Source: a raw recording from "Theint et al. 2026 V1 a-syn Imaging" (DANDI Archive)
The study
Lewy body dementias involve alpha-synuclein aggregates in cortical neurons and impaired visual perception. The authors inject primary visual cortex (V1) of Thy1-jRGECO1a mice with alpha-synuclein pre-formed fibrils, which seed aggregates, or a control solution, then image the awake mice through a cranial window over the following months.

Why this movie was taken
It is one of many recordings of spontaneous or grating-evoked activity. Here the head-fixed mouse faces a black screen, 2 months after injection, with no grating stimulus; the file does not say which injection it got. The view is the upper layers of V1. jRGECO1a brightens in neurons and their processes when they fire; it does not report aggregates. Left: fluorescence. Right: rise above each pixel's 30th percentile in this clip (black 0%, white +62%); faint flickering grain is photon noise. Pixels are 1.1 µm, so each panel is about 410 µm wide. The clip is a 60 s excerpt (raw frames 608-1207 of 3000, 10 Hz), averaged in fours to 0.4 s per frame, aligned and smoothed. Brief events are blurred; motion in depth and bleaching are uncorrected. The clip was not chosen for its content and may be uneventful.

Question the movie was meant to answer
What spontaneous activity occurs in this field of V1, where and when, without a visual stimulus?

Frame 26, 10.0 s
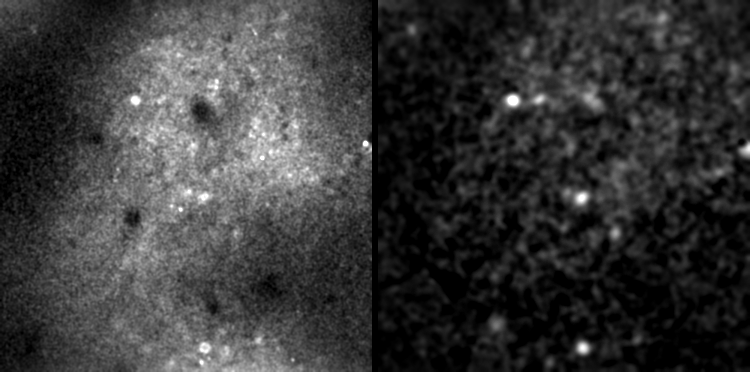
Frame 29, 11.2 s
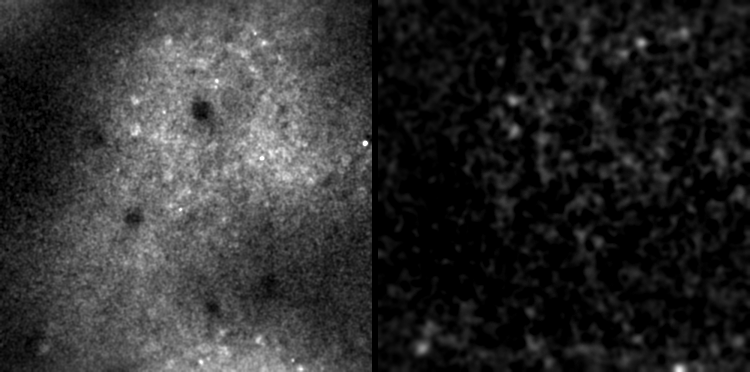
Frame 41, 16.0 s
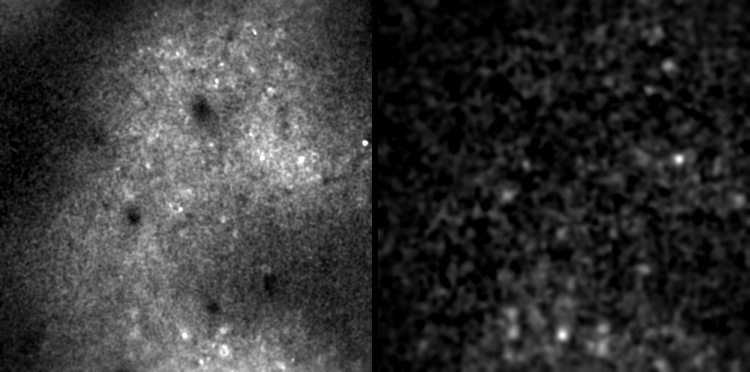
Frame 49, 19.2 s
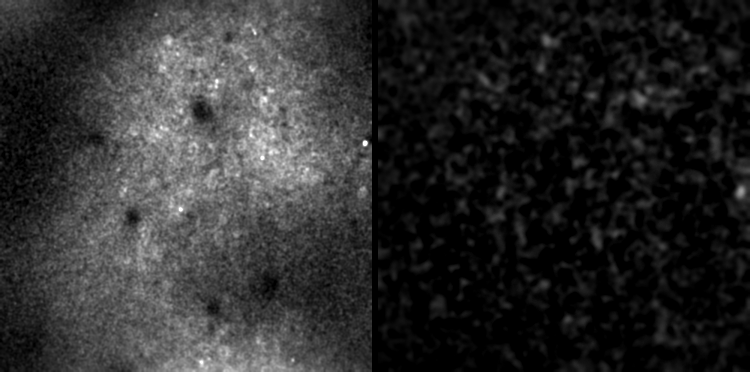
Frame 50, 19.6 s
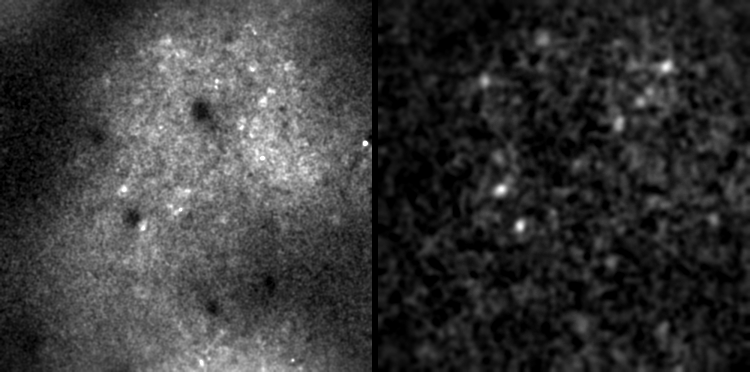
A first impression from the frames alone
The same four scattered neurons appear to fire together at 10.0 s and again at 47.6 s. Seen: the 10.0 s and 47.6 s rise maps share four compact sites, which agree to within a few µm on the contact sheets: the soma about 70 µm from the upper vessel, its companion, the central body and the bottom soma. The bottom soma lies more than 200 µm from the vessel pair. The notes linked only the bottom soma across the two events. Upper-field neuropil rises both times (about 4-7% and 10%). The offset order also looks alike: the bottom soma fades within about 0.4-0.8 s, while the vessel-side soma stays up to at least 10.8 s and 49.2 s. Inference: this could be the return of a spontaneous ensemble with a preferred pattern, rather than a new random draw from the active cells. Two events chosen from many frames may match by chance, and about a dozen sites were active at 47.6 s.

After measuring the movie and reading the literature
Same scattered visual-cortex neurons fire together twice
In one minute of a mouse facing a black screen, the same four scattered visual-cortex spots brightened together in two events 37.6 seconds apart, and the overall overlap between those events was larger than reshuffled activity usually gave, an ordinary sign of co-active cortical groups.

What cannot be tested comes first. There is no behaviour, no 10 Hz data, no second recording of this field, and only two recurrences. So the cause, millisecond order and lasting identity of any ensemble are open.

What is seen: four bodies, spread from beside the upper vessel to the bottom edge about 260 µm away, brighten by 40-85% in both events, at the same pixels, while surrounds rise by 3-14%. Outside the events they cross threshold only singly, at three frames of this minute. They are visible in plain fluorescence, so baseline division did not make them. Averaging to 0.4 s means 'together' is a coarse term.

Focus is an unlikely cause. Sideways shift is at most 0.4 pixel. Static texture is normal at frame 26 and low at 120-121, but equally low frames away from the events do not light these cells.

Is the overlap more than a redraw of active cells? Among 124 sites, six are shared at a strict threshold, where 0.73 are expected; 1 of 400 surrogates does as well across all pairs of times. Those six include three of the named four, not the central body. The test gives few false alarms and finds planted groups of five or six every time. Against it: the result is p 0.03-0.04 at the loosest threshold, not significant at 5 SD (p 0.057, with a shifted pair best), unstable in fixed bins, p 0.025 without three doubtful sites, and absent once the four named cells are removed. It rests on a small core, and chance keeps about 20%.

The repeated timing that the reader proposed is not supported: the bottom cell leads only in the first event, and the vessel-side cell outlasts it only in the second.

Interpretation: these sites probably tend to fire together (about 70%). Local wiring and a shared specific input or movement both fit. General arousal fits poorly: of the twelve largest whole-field jumps only frame 120 recruits the four. One of five other movies shows a comparable repeat at the strict threshold, two of five at the looser one.

Recurring co-active groups in spontaneous activity of awake mouse V1 are established (PMC8376248), leaving only one more example here. The source preprint could not be opened, and the injection is unknown, so nothing bears on alpha-synuclein.

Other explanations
(1) A specific shared input or movement recruiting these cells: not excluded, perhaps as likely as local wiring; behaviour is absent from the file. A GENERIC arousal or brightness signal fits poorly: of the 12 largest whole-field jumps, only frame 120 recruits A-D together; the largest, frame 84 (+12.2), leaves all below 2.4 SD. Counter-evidence: C alone rises at frame 4 (4.9 SD) and by 24% raw dF/F at 84, mostly shared with its surround (12%). (2) Chance: about 20%, given the threshold and bin dependence above and post-hoc choice of pair. (3) Axial motion: about 5%; texture is normal at frame 26, low at 120-121, but other low-texture frames do not light A-D. (4) One structure counted twice: A and B have different waveforms and C and D are far away; G/H may be processes, and dropping G, H and K weakens the test to p 0.025.

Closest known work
PMC8376248 (Long-term stability of cortical ensembles, eLife 2021), opened in passages, is nearest. Same: spontaneous activity in awake mouse V1 layer 2/3, two-photon calcium imaging, groups whose co-activation exceeds shuffled data, within 5 min sessions and for weeks. Differs: GCaMP6, static blue screen, several mice, long data, no alpha-synuclein model. Left as new: nothing beyond one more example in a jRGECO1a mouse of unknown injection. PMC8643497, opened in passages: fibril-seeded mice, somatosensory cortex; pair correlations raised during whisking, not when stationary; no recurring pattern in the passages read. PMC11015011 and PMC4815764: abstracts only.

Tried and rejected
Fixed bins: phase-dependent, since onsets straddle bin edges; reported as evidence against, and replaced by sliding windows after seeing it. Circular shift null (mean 0.55, maximum 6 of 5000, observed 7): too lenient because it destroys population events. Repeated onset order: not found. Generic arousal or brightness: poor fit. Same-field replicate: none. Could not be run: raw 10 Hz data, the other 2400 raw frames, behaviour, injection identity.
PROCESSING: baseline division, 2.8 px smoothing, four-frame averaging and the 60 s excerpt cannot create four distant bodies twice; they are visible in the undivided fluorescence. Averaging to 0.4 s does merge events, so 'together' means within 0.4-0.8 s, not synchronous. The excerpt limits the sample to two recurrences and makes 'silent otherwise' true only for this minute.

